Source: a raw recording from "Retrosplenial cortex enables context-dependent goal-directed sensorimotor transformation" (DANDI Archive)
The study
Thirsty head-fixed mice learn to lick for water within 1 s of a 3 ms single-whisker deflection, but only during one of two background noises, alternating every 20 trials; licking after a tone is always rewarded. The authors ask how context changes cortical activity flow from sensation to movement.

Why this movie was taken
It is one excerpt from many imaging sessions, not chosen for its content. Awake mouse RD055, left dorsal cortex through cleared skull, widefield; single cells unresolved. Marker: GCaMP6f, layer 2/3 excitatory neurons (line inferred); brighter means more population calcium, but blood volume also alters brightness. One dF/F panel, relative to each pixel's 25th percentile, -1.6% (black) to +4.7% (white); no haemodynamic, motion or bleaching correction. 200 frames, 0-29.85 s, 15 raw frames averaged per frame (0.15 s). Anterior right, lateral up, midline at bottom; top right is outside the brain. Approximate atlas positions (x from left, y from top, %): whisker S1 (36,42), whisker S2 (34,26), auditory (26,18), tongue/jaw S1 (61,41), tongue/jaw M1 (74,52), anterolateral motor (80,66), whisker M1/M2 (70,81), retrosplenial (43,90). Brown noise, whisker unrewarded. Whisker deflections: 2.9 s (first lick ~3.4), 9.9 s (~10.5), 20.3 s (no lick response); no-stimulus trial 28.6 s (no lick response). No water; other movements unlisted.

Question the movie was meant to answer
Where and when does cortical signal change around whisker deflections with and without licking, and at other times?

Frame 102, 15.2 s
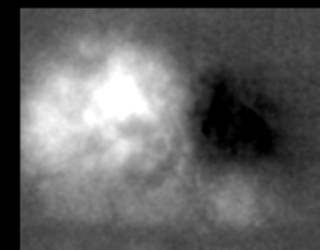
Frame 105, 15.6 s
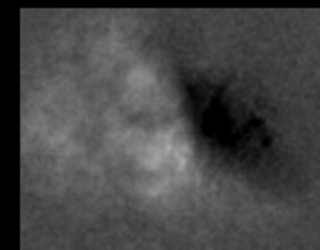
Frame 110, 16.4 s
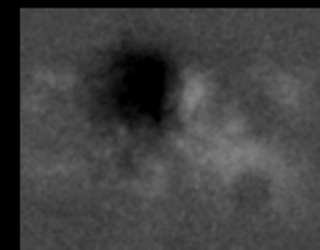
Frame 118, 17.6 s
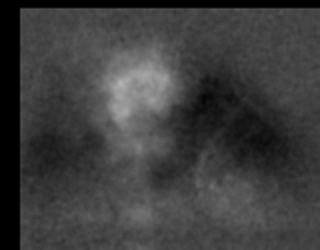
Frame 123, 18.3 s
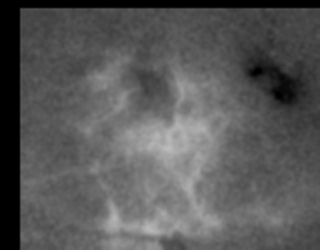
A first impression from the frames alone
Smooth, vessel-free darkness follows the largest burst and ends in a new burst at the same site. Seen: after saturation at 15.2 s, a smooth oval fills S1-S2 below the display floor by 17.0 s, with no branching visible. It differs from the tree-like darkness at 4.2-5.8 and 9.6 s. By 17.6 s the same territory is bright in a horseshoe. Established: arterial dilation lasts about a second or more and should not reverse to this extent in 0.6 s. Inference: there may be two kinds of dark event, an arterial one and a diffuse one made of capillary blood and/or a synchronous pause in firing, the latter ending in rebound. Display clipping hides depth and could hide vessels inside the oval, and a strong new calcium signal could simply mask persistent blood absorption.

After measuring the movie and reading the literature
A brief dark patch, possibly a cortical pause
In one movie of an awake mouse, the whisker-touch area of the brain flares, goes smoothly dark for about one second and then partly lights up again; a short pause in nerve-cell firing is the likeliest cause, but neither firing nor blood was measured separately.

The decisive tests, a blood-sensitive channel and neural firing, do not exist for this clip; the cause stays inferred.

What is seen: with no listed stimulus, whisker S1/S2 of mouse RD055 flares at 15.15 s, fades over a second, then darkens abruptly. The darkness starts near S2 at 16.05-16.2 s, spreads medially to about 11 mm2 at 16.95 s, and clears. At 17.55 s 70% of the oval is briefly bright. The outside-brain corner is flat, so illumination does not explain it.

Averaging 15 raw frames and light smoothing act on every event alike and cannot create a patch that spreads over five frames. The percentile zero can make ordinary troughs dark, and clipping hides depth and any central vessels. The one-frame fall of 1.24% does not depend on the zero. The clip is an excerpt, and the comparison events were picked by eye.

The contrast with branching darkness is real to the eye but overstated. Arteries darken during the oval too, by 0.13-0.19% in the pixels that remain usable. In favour of a non-vascular part, at 4.35 s arteries are darker (-0.25%, independent template) while tissue in the same territory is bright. Against it, at 9.6 s a branching event combines similar artery contrast with similar tissue darkness; texture measures overlap and failed on GFP, and RD052's branching event is about as fast. The artery dip follows the burst by about 1.6 s, as hyperaemia would.

Smooth patches occur in 3 of 5 GCaMP movies, 2 of 4 mice, and 0 of 1 GFP movie. The burst-dark-bright sequence holds for 2 of 4 inspected smooth events. Across sites, dark minima are not followed by more brightness than random windows, so rebound as a rule is not supported.

The best explanation, about 60%, is a local drop in firing within slow wakeful fluctuations, plus mild dilation; blood as the main cause remains possible at about 22%. Large slow fluctuations in layer 2/3 barrel cortex are reviewed in PMC6331430, local awake waves in PMC10015011, and a shorter stimulated off-then-rebound sequence in PMC10328504. GFP occlusion can rival sensor signals (PMC12119086). The passages read of the source paper report averages and quiet-window correlations, no single dark events.

What remains new is small: a mapped example, and a caution that branching and smooth darkness in uncorrected data may not be one signal. Unclipped data with reflectance, or layer 2/3 spiking, would settle it.

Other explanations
1. Blood volume after the burst explains most of the darkness: about 22%. For: artery contrast dips about 1.6 s after the burst, near the oval's darkest moment; overlap with the 9.6 s event; clipping hides the centre. Against: smooth moving front, patchy recovery, and the 4.35 s dissociation; the recovery (1.0-1.2% a frame) exceeds the GFP clip's 0.86% but not RD052's 1.23%, and new calcium could mask blood.
2. Ordinary troughs made to look dark by the percentile zero: about 13%. For: about a quarter of each pixel's frames lie below zero by construction. Against: the 1.24% one-frame fall and the spread do not depend on the zero.
3. Abnormal interictal-like discharge then silence: about 4%. Against: the oval stays above +2.6% for three frames and peaks are near 5%; published events are brief, stereotyped and can exceed 10%.
4. Movement, focus or illumination: about 1%. The corner is flat and the patch local.
Rebound as a rule: not supported; maximum within 0.6 s after dark minima has median 0.83% against 0.97% in random windows here.

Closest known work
Nearest: PMC6331430 (opened, passages), a review: layer 2/3 barrel-cortex neurons show large <10 Hz membrane fluctuations in quiet wakefulness. Same area and layer; intracellular, not a mapped dark patch. Left as new: only a mapped calcium example lasting about 1 s after a burst, with a partial artery-contrast test.
PMC10015011 (opened, passages): local waves, sources and sinks in awake mouse cortex by voltage imaging. Similar moving patterns; no post-burst dark patch in the passages read.
PMC10328504 (opened, passages): electrical stimulation in awake mice gives excitation, about 125 ms off period and rebound. Same sequence; evoked and much shorter.
PMC12119086 (opened, passages): GFP signals show haemodynamic occlusion comparable to sensor signals, tied to vessel dilation. Supports the blood rival.
PMC5604087 (opened, passages): aberrant events in GCaMP6 lines; larger, brief, stereotyped.
PMC12632314 (abstract only): light-induced local ON/OFF periods in awake mice.
PMC5401891 (abstract only): layer 2/3 voltage slow waves, said also to occur in resting wakefulness.

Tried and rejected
Frame-to-frame speed as a test of blood against calcium: branching events are as fast. High-pass variance and ridge strength: overlap between the oval (ratio 0.085-0.139) and the 9.6 s event (0.104-0.176), and zero variance excess for GFP despite visible arteries. Template correlation in the oval: weak but positive at 16.2-17.25 s (up to 0.36), against the vessel-free reading. Rebound rule across sites: null. Clip-wide frontal-whisker correlation: +0.36, so no standing antiphase. The clipped-blob list counted black borders and GFP's frame-1 floor, so later masks or frames exclude these.

